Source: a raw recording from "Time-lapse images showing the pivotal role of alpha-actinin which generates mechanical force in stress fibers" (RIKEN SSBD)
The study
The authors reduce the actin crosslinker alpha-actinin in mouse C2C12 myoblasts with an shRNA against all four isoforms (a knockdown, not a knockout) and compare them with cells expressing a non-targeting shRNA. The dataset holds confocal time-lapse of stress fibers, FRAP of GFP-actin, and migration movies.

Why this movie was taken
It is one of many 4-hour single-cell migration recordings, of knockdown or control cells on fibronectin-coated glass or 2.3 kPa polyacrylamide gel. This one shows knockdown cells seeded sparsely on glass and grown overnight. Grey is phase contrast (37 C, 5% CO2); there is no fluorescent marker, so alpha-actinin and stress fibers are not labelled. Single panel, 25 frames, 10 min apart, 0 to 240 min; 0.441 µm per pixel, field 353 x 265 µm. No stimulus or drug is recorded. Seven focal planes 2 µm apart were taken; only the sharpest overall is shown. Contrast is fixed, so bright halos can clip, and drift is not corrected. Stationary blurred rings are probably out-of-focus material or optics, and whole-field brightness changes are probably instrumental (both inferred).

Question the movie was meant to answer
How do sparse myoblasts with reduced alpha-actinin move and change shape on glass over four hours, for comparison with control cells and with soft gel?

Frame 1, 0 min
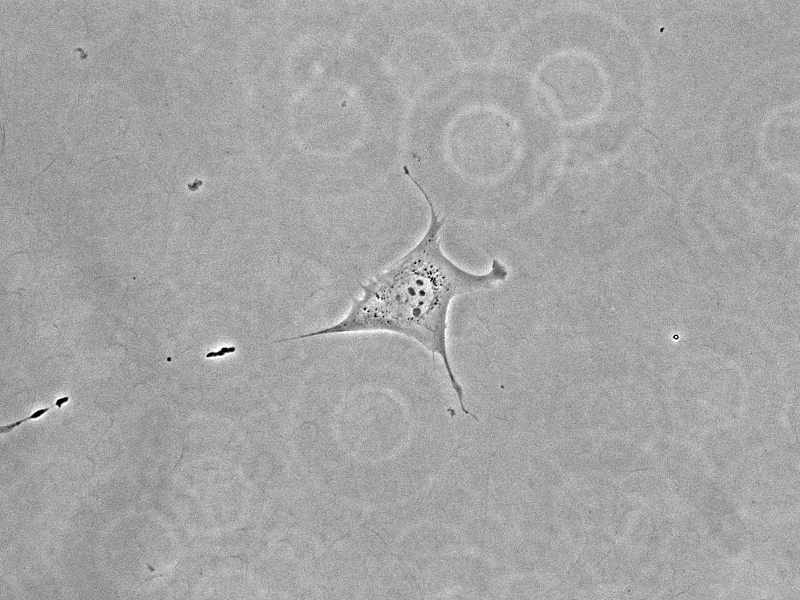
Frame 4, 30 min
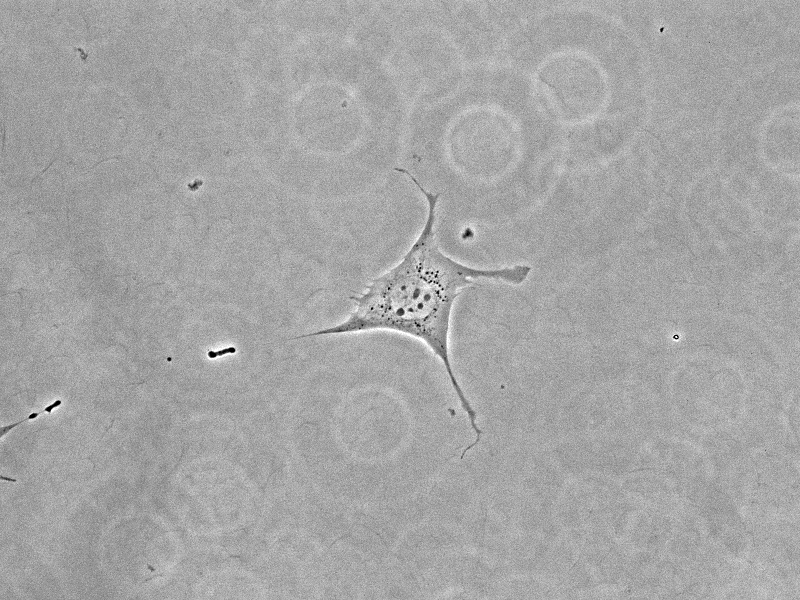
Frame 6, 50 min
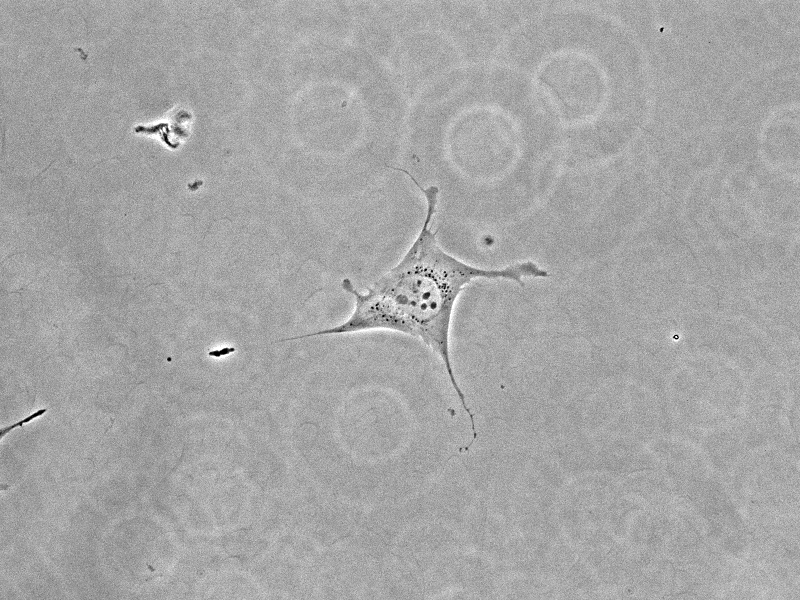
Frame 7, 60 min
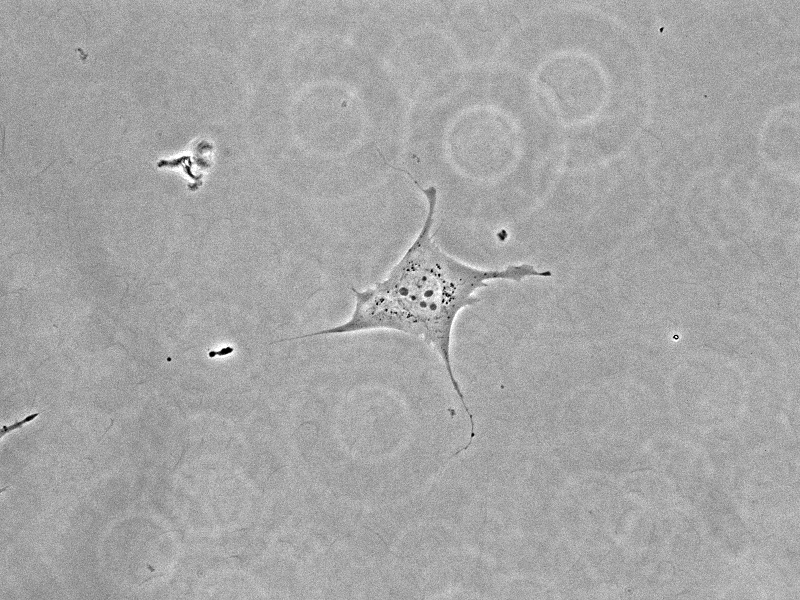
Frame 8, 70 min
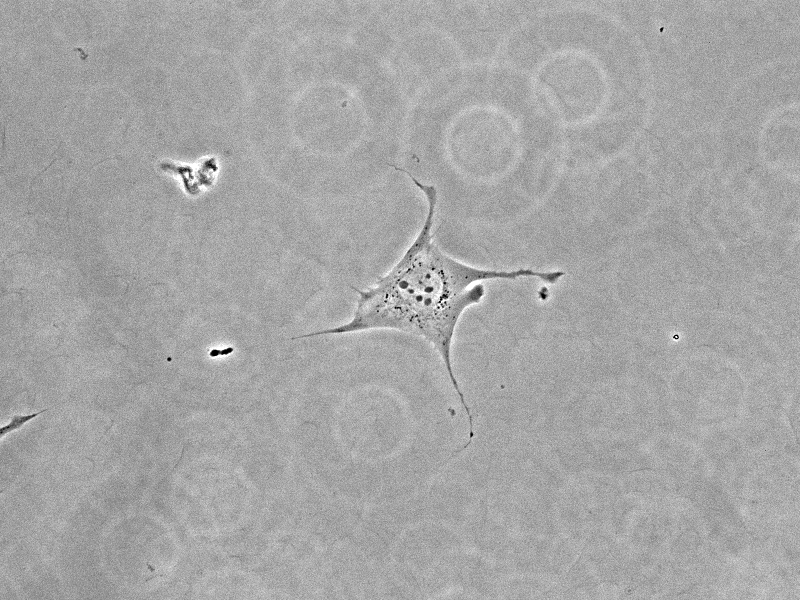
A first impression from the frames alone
The nucleus turns most of a full revolution, mostly before travel, with a pause and brief reversal. Seen: the nucleoli keep their mutual arrangement while turning clockwise, about 290° net by the notes' estimates. The turn is fast early, when the nucleus barely moves. It stalls or reverses near 120-150 min and resumes during travel. Known: dynein on microtubules, or actin flow coupled through LINC, can turn nuclei in other cells. Inference: weak or few actin cables over the nucleus could leave it free to spin, which would link rotation to reduced alpha-actinin. The notes' three control nuclei turned far less, but those cells were broader or elongated, so cell shape is an equal explanation.

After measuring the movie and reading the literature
A cell's nucleus turns while the cell stays
In one star-shaped muscle precursor cell with reduced alpha-actinin, the nucleus turned about four-fifths of a full circle in four hours while the cell's arms stayed in place; only 1 of 11 nuclei followed did this, nuclear turning is already known, and these movies cannot show that losing alpha-actinin caused it.

What cannot be tested here comes first. There is no rescue, no set of cells matched for size and shape, no image of actin or microtubules over the nucleus, and no 3D record. The source paper could not be opened. So cause and mechanism are untested.

What is seen is clear, in one cell. The nucleoli of this alpha-actinin knockdown myoblast form a pattern that can be followed through all 25 frames. It turns 285° clockwise net, close to the first reader's 290°. Matching the first frame directly to the last gives 288°. Between 120 and 150 min it turns back by about 25°, then resumes. The arms stay in place, and registration of the outline finds no rotation, though slow drift below about 1° per frame would be missed. Each frame is one focal plane, not a projection or an average, so processing does not explain the turn.

The timing needs correction. The nucleus turns fastest in the first hour (108°) and slower in the second (61.5°), but after the pause it again averages about 1.6° per minute. The net turn is 170° in the first half and 116° in the second. The nucleus makes less net headway early, yet it jitters over a path of about 22 µm, so it is not still.

Granules around the nucleus move round in the same direction early on, but two measures disagree about how far (173° and about 80°). Whether the nearby cytoplasm turns with the nucleus is therefore open.

Near-full rotation was seen in 1 of 11 nuclei: 1 of 6 knockdown and 0 of 5 control. Turns above 100° were seen in 2 of 6 knockdown nuclei and 0 of 5 control, a split that chance gives about one time in four. The second of these was an oval nucleus that seemed to realign. Control nuclei are not fixed: a multi-armed one turned 65-70°, and two others 52° and 42°. The main cell is also the smallest of those measured, so size, shape and knockdown cannot be separated.

From established knowledge, dynein on microtubules or actomyosin flow can turn fibroblast nuclei; those papers were remembered, not retrieved. The nearest paper opened, the authors' own review, says alpha-actinin loss speeds actin and myosin flow and alters nuclear shape and position, without describing rotation in the passages read. That makes a link plausible, no more.

The best reading is a well-measured single case of a known behaviour. Many control, knockdown and rescued cells on matched micropatterns would be needed to go further.

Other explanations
1) Loss of alpha-actinin frees the nucleus or raises actin flow (about 15% as a material contributor; untested). For: the two turns above 100° are both knockdown; the authors' review says depletion speeds actin and myosin flow and alters nuclear shape and position. Against: 4 of 6 knockdown nuclei did not exceed 100°: KD3 net 42-56° and wandering, KD4 about 60° before mitosis, KD2 central about 76° with unreliable steps, KD2 upper left reached 62° and fell back to about 25° before leaving the field; controls reach 65-70°, 52° and 42°; 2 of 6 against 0 of 5 is compatible with chance; the main cell is also the smallest (about 3,000 µm² in frame 1 against 4,670-7,180 µm² in six others, one of them running off the field). 2) Rotation merely follows cell reshaping: probable for the second knockdown nucleus, an oval one realigning, and for the multi-armed control; unlikely for the main cell, whose arms keep their orientation (10%), though its right arm grows and the cell slowly enlarges (2985 to 3815 µm²). 3) Early mitosis: KD4 divides at frames 14-17, but the main nucleus keeps its boundary and nucleoli to 240 min, so unlikely; cell-cycle stage is otherwise unknown. 4) Tracking, drift or display artefact. Only one plane per time point is shown, the sharpest of seven and the same throughout; there is no projection or averaging, and choosing one plane cannot turn an asymmetric pattern through 285°. Ten-minute sampling could in principle hide a whole extra turn or back-and-forth motion between frames; the largest measured step is 32.5° and the search limit was 48°. Rejected for net orientation. 5) Tumbling: the pattern keeps its handedness and spacing, so large tumbling is unlikely, but tilt was not measured in 3D.

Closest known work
Nearest opened: PMC11347286 (passages), by the authors, covering the same C2C12 alpha-actinin knockdown. Same: alpha-actinin is enriched in the perinuclear actin cap and its depletion alters nuclear shape and position (citing Shao 2010, Maninová & Vomastek 2016, Senger 2019; none opened). Differs: no rotation in the passages read. What is left as new is only a measured angle-time trace for one knockdown C2C12 nucleus. PMC2978680 (opened, passages): ACTN4 knockdown in lung fibroblasts enlarges cells and nuclei; no rotation found. PMC10317153 (opened, passages): nesprin-1 and microtubule motors in C2C12 nuclear positioning; no match for rotation. PMC10931191 (opened): no match for rotation. From memory only, not retrieved: Levy & Holzbaur 2008 (dynein and nuclear rotation in fibroblasts), Kumar et al. 2014 (actomyosin and nuclear rotation), Brosig et al. 2010 (nucleus-cytoskeleton link, nuclear rotation and myogenesis). Leads, not tests.

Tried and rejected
Whole-cell turning: no outline rotation on a 2° grid (slow drift below about 1° per step not excluded, and no positive control for this test). Accumulated tracking error: rejected by direct long-lag matches. Automatic tracks of KD2 central and KD4 in a check drifted or ran through mitosis and were discarded; the KD2 central retrack still has doubtful steps (correlation down to 0.44). KD2 upper left left the field after about frame 18, so later values are void. The first NT5 multi-armed track had a bad first step (0.41) and was replaced by tracking both ways from frame 13. Granule co-rotation: direction agrees, but two measures disagree (173° against about 80° in 120 min), so a co-turning cytoplasm is not established. NT6 cells merged in segmentation; their areas are not used. My first draft said 'fast early' held only for the first step; the hourly sums (108°, then 61.5°) contradict that and it is corrected.

